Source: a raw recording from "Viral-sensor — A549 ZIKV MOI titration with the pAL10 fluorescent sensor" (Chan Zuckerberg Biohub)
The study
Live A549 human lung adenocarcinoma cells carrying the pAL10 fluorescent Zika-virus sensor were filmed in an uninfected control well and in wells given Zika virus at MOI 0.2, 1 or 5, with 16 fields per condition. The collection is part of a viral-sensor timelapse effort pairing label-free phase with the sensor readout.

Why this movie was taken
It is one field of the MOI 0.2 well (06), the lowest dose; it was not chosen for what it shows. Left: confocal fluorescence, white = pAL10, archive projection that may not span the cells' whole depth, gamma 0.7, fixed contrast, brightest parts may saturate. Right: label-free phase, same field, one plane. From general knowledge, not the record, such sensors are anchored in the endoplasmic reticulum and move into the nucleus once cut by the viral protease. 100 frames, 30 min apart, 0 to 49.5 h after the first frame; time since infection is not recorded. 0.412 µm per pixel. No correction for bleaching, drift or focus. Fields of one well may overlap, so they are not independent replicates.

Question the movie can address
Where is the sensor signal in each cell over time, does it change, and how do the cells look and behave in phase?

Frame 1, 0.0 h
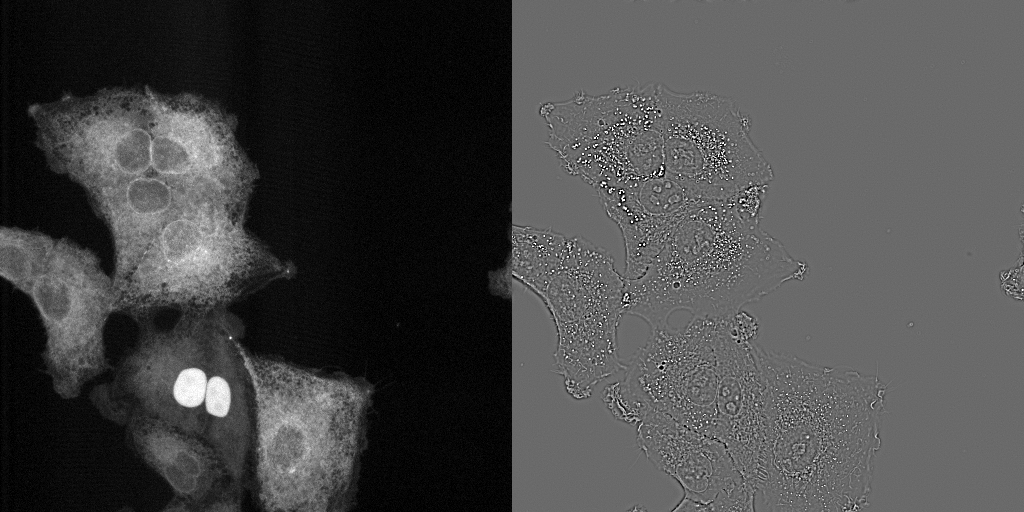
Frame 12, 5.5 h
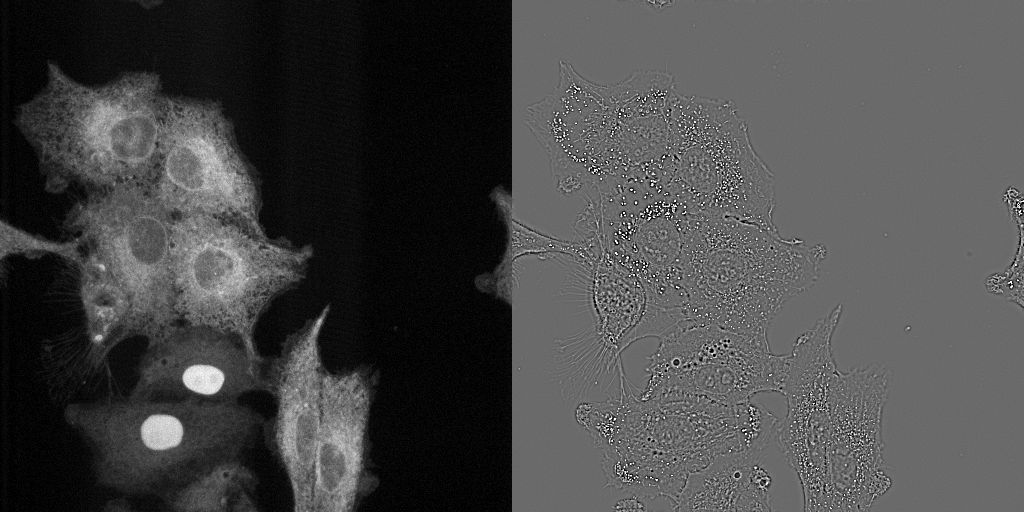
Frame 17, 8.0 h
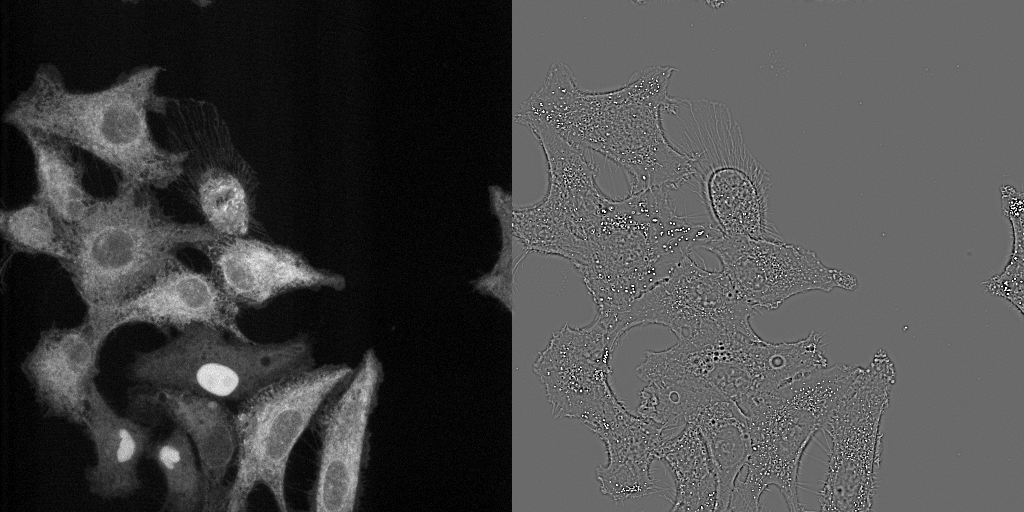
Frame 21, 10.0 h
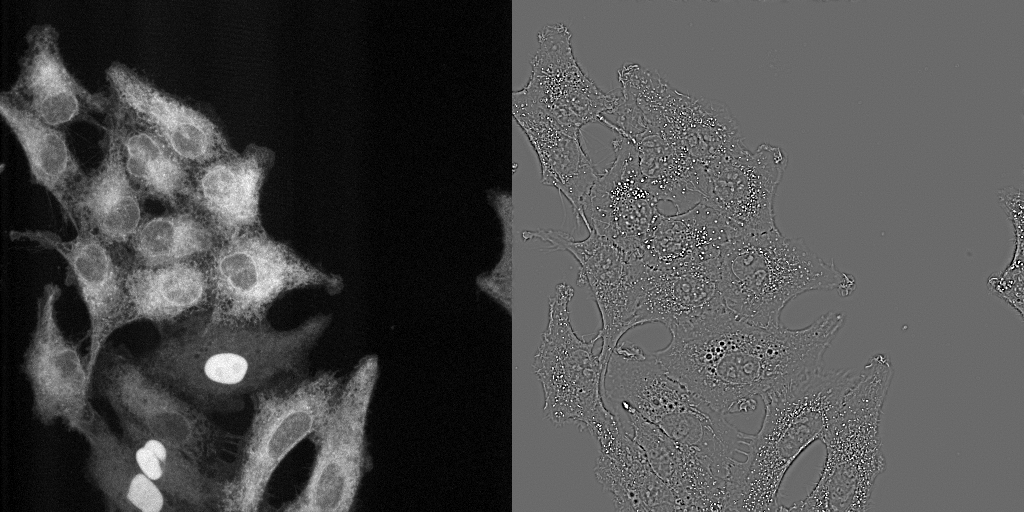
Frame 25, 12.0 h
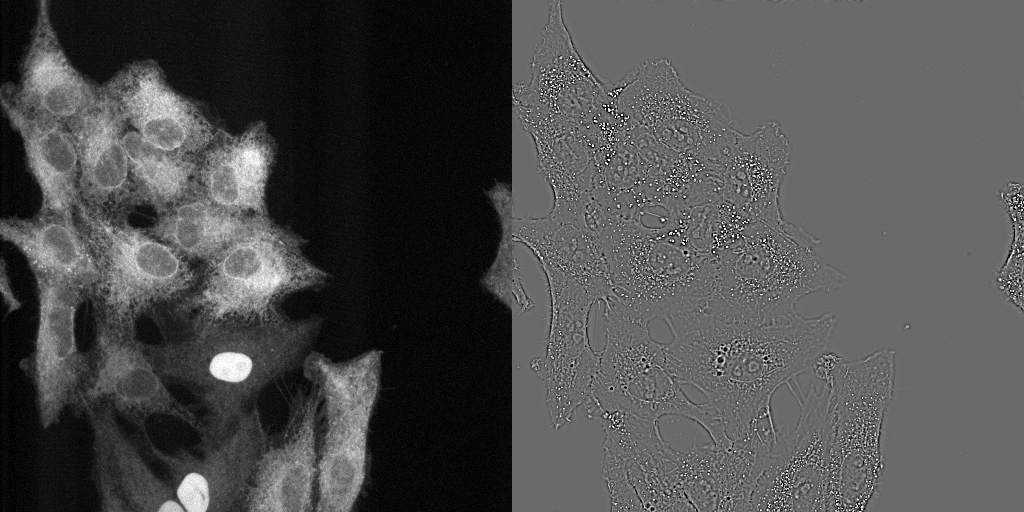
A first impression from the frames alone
The founder switched lineage looks like a different kind of sensor state from every later switch. Seen: at 0 h the founders have saturated nuclei in dim, smooth, diffuse cytoplasm with no obvious puncta. Their nuclei contain darker nucleolus-like patches, and all three lineage members survive to 49.5 h. Later switchers show an ER pool that thins to puncta, then dark speckled cytoplasm around an evenly filled nucleus. The brightness ranking also reverses: founders are the brightest at 0-12 h, yet from about 39 h they are greyer than several late-switched nuclei, which keep brightening to saturation. Uniform bleaching alone should not reverse the ranking. Inference: founders may carry a fixed pool of untethered or truncated sensor, or a very old tolerated infection with sensor synthesis shut down. Either would make them false positives, or a distinct infection state, in a simple nuclear-signal count.

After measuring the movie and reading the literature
Two starting cells look like false sensor positives
Two neighbouring cells whose nuclei already glowed when filming began, and the daughters of one, kept a steady, smooth glow for two days and one branch kept making the glowing protein, unlike the cells that switched on later, so they may carry a sensor without its anchor rather than an infection, which was not tested.

What is missing comes first. There is no antigen stain, inhibitor or sensor blot, and none of the three uninfected fields opened shows a founder-like cell. The cause is therefore untested, and the case rests on one lineage.

When filming begins, two adjacent cells already have bright nuclei in a dim, smooth cytoplasm. The first reader said they are in a different sensor state from later switchers. That holds. A nucleus-to-cytoplasm ratio of 4.8-8.2 together with a puncta index below 0.25 is sustained in 6 of 6 founder track segments, in 0 of 8 later segments of the same movie and in 0 of 18 at MOI 5. The cut-offs were set after looking. The founder ratio hardly changes (0.90-1.16-fold), while 5 of 8 and 15 of 18 others rise at least 1.3-fold.

The brightness order reverses only in part: by frame 76 two late nuclei exceed all three founders, but not every late nucleus does. "Saturated" overstates the founders. No single mark is diagnostic: some MOI 5 switchers lose their puncta and one gains nucleolar shading, but at ratios of 11-26.

The fixed-pool idea is not supported. In the one founder division, signal spreads evenly through the rounded cell and re-enters both daughter nuclei within about 30-60 min. One daughter stays in view throughout, and alone regains the mother's nuclear sum, about 970 against 960-1,150, while field signal falls. The protein is still being made. The other daughter leaves and re-enters, so its identity is inferred. Projection and gamma make these sums approximate, but cannot make neighbours in one frame differ in texture.

Timing argues against this inoculum: the MOI 5 field has no filled nucleus at frame 1 and fills convincingly only around 12-14.5 h; the main field's first new filling is near 14.5 h. Some late nuclei are indented by a paranuclear body, not seen beside founders.

I conclude that a heritable, anchorless nuclear form of the sensor is likeliest, about 70%, making these cells false positives in a simple nuclear count. A tolerated older infection remains at about 18%.

The record has no paper. The nearest opened work, FlavER, shows that released GFP-NLS fills nuclei progressively; the passages read do not describe a constant, dividing nuclear-from-the-start lineage. The practical lesson is modest: exclude cells nuclear at the first frame, and score change rather than state.

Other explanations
1. Fixed pool with synthesis shut down: about 3%. Against: the continuously tracked daughter regains the mother's nuclear sum despite dimming. Caveat: area x median in a projection.

2. Old, tolerated infection from before filming, with new sensor cut as it is made: about 18%. For: some MOI 5 cells lose puncta and one gains nucleolar shading; no antigen data; no uninfected example of the founder state. Against: 0 of 18 MOI 5 segments and 0 of 8 late segments settle at the founder state; most climb to higher N/C. Division does not exclude infection, since late switchers also divide.

3. Ordinary early infection from this inoculum: about 5%. Against: filling about 12-14 h before others and no progression. Time since infection is unknown.

4. Non-viral protease cleavage or stress: about 4%; would need stable, complete cutting through a division.

5. Imaging artefact: unlikely. Projection, gamma, clipping, focus and bleaching act on all cells in the same frames, yet neighbours differ in texture and ratio. They can distort the sums and exact ratios, and clipping hides dark patches in the brightest late nuclei.

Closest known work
Nearest: PMC9640912 (passages opened), FlavER, an ER-anchored GFP-NLS released by flavivirus proteases including Zika's. Same: cleaved GFP-NLS fills the nucleus and rises over time in dengue-infected cells, not seen in mock cells. Differs: U2OS, dengue time-lapse; its FlavCyt control lacks anchor and NLS. The passages read do not report a lineage nuclear from the start. Left as new: one dividing lineage with a constant nuclear state beside progressive switchers.

PMC11203561 (passages opened): SARS-CoV-2 PLpro ER-to-nucleus sensor. Same readout; differs in virus, protease, and in NLS signal accumulating in nucleoli rather than being excluded.

PMC5697845 (abstract only): dengue NS3 sensor releasing NLS-Cre. PMC12432904 (abstract only): mutations in vector transgenes; how pAL10 was delivered is unknown.

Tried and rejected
First segmentation merged touching founder nuclei and gave spurious hits. A seeded backward tracker jumped from A1 to B and lost S2/S4 on contact, so those tracks were discarded for area-gated linking. N/C > 3 hits in the uninfected and second MOI 0.2 movies were inspected: bright cell bodies, plus one compact bright object at frame 48 of the MOI 0.2 field that is not founder-like. Smooth cytoplasm, nucleolar shading and nuclear shape were each rejected as stand-alone markers because MOI 5 nuclei overlap. Phase crops were not discriminating. An even simpler claim, that every late N/C rises, was rejected: 3 of 8 late and 3 of 18 MOI 5 segments rise less than 1.3-fold. Literature searches for false-positive nuclear cells found nothing direct.

